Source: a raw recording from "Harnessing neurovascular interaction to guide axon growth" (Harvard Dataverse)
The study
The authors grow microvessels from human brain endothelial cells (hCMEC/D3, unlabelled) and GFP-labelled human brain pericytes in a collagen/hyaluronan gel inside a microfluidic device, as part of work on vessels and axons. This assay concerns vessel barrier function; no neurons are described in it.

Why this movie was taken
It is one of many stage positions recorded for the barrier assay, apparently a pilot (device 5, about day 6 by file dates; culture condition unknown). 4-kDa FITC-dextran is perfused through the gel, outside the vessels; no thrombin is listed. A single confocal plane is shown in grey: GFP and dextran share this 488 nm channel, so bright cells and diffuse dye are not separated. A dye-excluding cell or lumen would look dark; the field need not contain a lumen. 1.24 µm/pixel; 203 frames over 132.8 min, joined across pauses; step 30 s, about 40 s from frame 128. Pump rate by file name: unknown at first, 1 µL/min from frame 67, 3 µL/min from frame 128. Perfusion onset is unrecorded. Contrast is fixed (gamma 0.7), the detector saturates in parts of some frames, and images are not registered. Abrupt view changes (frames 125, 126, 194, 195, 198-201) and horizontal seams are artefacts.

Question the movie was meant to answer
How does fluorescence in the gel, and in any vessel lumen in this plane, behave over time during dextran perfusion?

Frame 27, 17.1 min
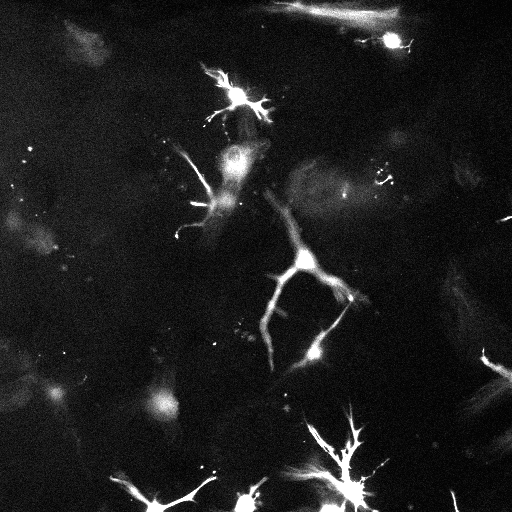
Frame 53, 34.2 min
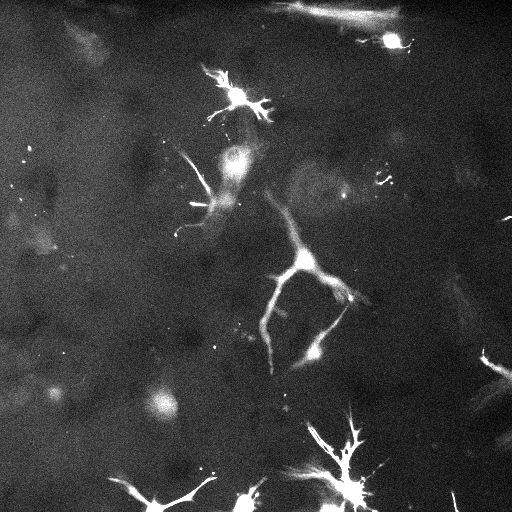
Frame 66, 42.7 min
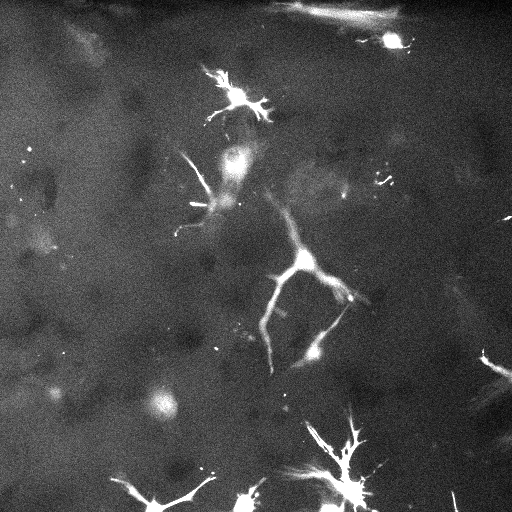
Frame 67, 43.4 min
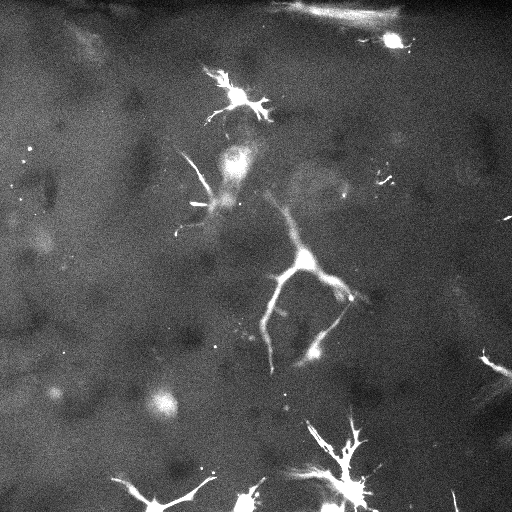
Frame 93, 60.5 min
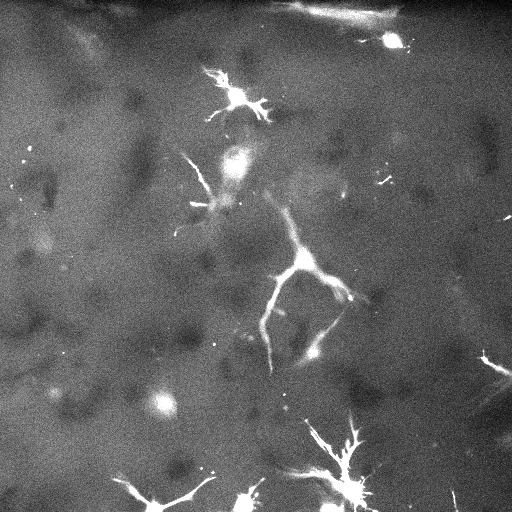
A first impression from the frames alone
A GFP-positive pericyte lobe is replaced by dye-excluding lobes at almost the same place. Seen: for the first ~35 min the lower lobe, where several arms meet, is brighter than the gel. It fades from about 60 min, small dark gaps appear there by 77.6 min, and from about 105 min to the end a multi-lobed dark body fills nearly the same spot once the ~7 µm field shift is allowed for. The notes describe the dark streaks but not that they replace GFP signal. Inference: the plane may have drifted from pericyte into an unlabelled cell stacked directly on it, which would be close pericyte-endothelial apposition. Alternatively, this part of the pericyte lost GFP by bleaching or local damage and now excludes dye itself, so some 'endothelial' excluders could be dim pericytes. Focus drift is the leading explanation.

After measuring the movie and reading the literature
Bright pericyte lobe looks dark as dye rises
One glowing lobe of a support cell came to look like a dark body mainly because the dye around it became brighter than the lobe, with small movements of the sample probably adding to the change; whether a second, unlabelled cell lies there cannot be told from this movie.

The reader saw one glowing pericyte lobe replaced by a dark, dye-excluding body. The reversal is real in that one lobe. After correcting image shift, the late dark body covers 69% of the early lobe, or 46-82% depending on threshold, and the lobe goes from 40 times brighter than adjacent gel to 0.72 of it.

What cannot be tested comes first. There is one plane, one colour and no marker, so depth, contact and the identity of dark objects are unknown.

The sequence differs from the description. The lobe does not fade from 60 min: its brightness is nearly level from frame 20 to 119 (0.51 to 0.58) while gel dye rises about twentyfold. GFP-like signal then drops around frames 124-126 and 159-160, with image jumps or slides. Lobe and gel cross between frames 154 and 159. The apparent replacement is thus mainly dye overtaking the lobe, with GFP loss hastening it.

Why the lobe stays level is less certain. The simplest reading is that an intact pericyte excludes dye while its GFP is constant: dye slope is near zero before the jumps, 0.20±0.06 across an unimaged pause and 0.48±0.05 in the late fast rise, and a GFP-like intercept of 0.3-0.44 remains at the dark site. But a control weakens it. At an earlier pause with no dye the lobe lost 0.035; the same loss hidden in the tested pause would give a slope of 0.88. Of 23 unsaturated GFP objects only 5, including the lobe, had low slope in all three tests, and 13 dropped at the no-dye pause. Slow defocus may imitate exclusion. I put the same-pericyte reading at about 55% and the reader's stacked unlabelled cell at about 25%. Bleaching is unlikely: GFP pixels were flat over the first 12 frames.

The lower-left dark lobe has almost no GFP and is visible by frame 53 beside the bright lobe. It is a neighbour and replaced nothing.

In 0 of 3 other fields are dark bodies commoner over lost GFP than elsewhere, and another pericyte here vanishes without one.

Could processing make it? Display gamma was undone, and averages spanned only a few frames. Single-plane sampling and the shared channel, however, are what make a dim cell look like a dark one. Saturation affects late slopes.

The source passages read do not report this. The nearest opened paper states that labelled cells can share the dye's colour if brighter than it. What remains is a caution, not a discovery: in this assay a dark object need not be endothelial.

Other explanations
(1) The plane moved from pericyte into an unlabelled cell stacked on it, as the reader proposed: about 25%. For: GFP intercept halves, partly in steps with image jumps; lobe dye slope rises from near 0 toward that of the GFP-free excluders; slow defocus is likely. Against: intercept of 0.3-0.44 remains at the dark site, though out-of-focus GFP could supply it. Untested: depth, markers. 
(2) Gradual defocus of the lobe offset by dye signal, with a dark neighbour at another depth overlapping by chance: about 15%. For: no enrichment in 3 other fields; 13 of 23 objects fell at a no-dye pause. Against: strong overlap at this site, 62-73% at middle thresholds. 
(3) Photobleaching or local GFP loss: about 5%. Against: pre-dye GFP pixels flat, 0.431 at frame 1 and 0.432 at frame 12; some structures brighten at the main jump (5 gains, 19 losses, 48 flat). For: losses outnumber gains throughout (45 vs 7 by frame 122; 46 vs 0 from 147 to 179), though rising dye lowers the contrast used there. 
(4) Registration or display alone: not enough to explain it.

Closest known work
Nearest: PMC10902105 (opened, passages), a shadow-imaging review: cells look dark in extracellular dye, and labelled cells can share the dye's colour on one detector if brighter than the dye. Same: the condition whose failure gives this reversal. Differs: brain tissue; in the passages read, no dye ramp crossing a labelled cell. Left as new: only this one example in a pericyte. 
PMC8341626 (opened, passages): negative contrast with dextran; GFP cells dark in a separate dextran channel. Same: GFP cells exclude dextran. Differs: mouse tissue, two channels. 
PMC4512698 (opened, passages): pericyte-covered vessels with 4-kDa FITC-dextran; dye inside vessels. 
PMC6551886, PMC11252484 (search abstracts only, not opened): pericyte-endothelial contact in 3D brain vessel models.

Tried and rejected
Library phase correlation failed on a keyword, replaced by plain cross-correlation and feature tracks; one track jumped to another object and was ignored. Part of a check stopped on a formatting error; the bleaching check was rerun. The pause 66|67 test first seemed decisive; the no-dye pause control and the 23-object count removed that, and the probability was lowered. Field07 slopes for sharp GFP were strongly negative (median -5.2 and -1.4), as were field16's (-1.3), which shows that GFP loss breaks the constant-GFP assumption there; not used as proof. Another lost pericyte in the main movie was not replaced by a dark body. A field01 candidate was a dark body beside, not under, the GFP cell.

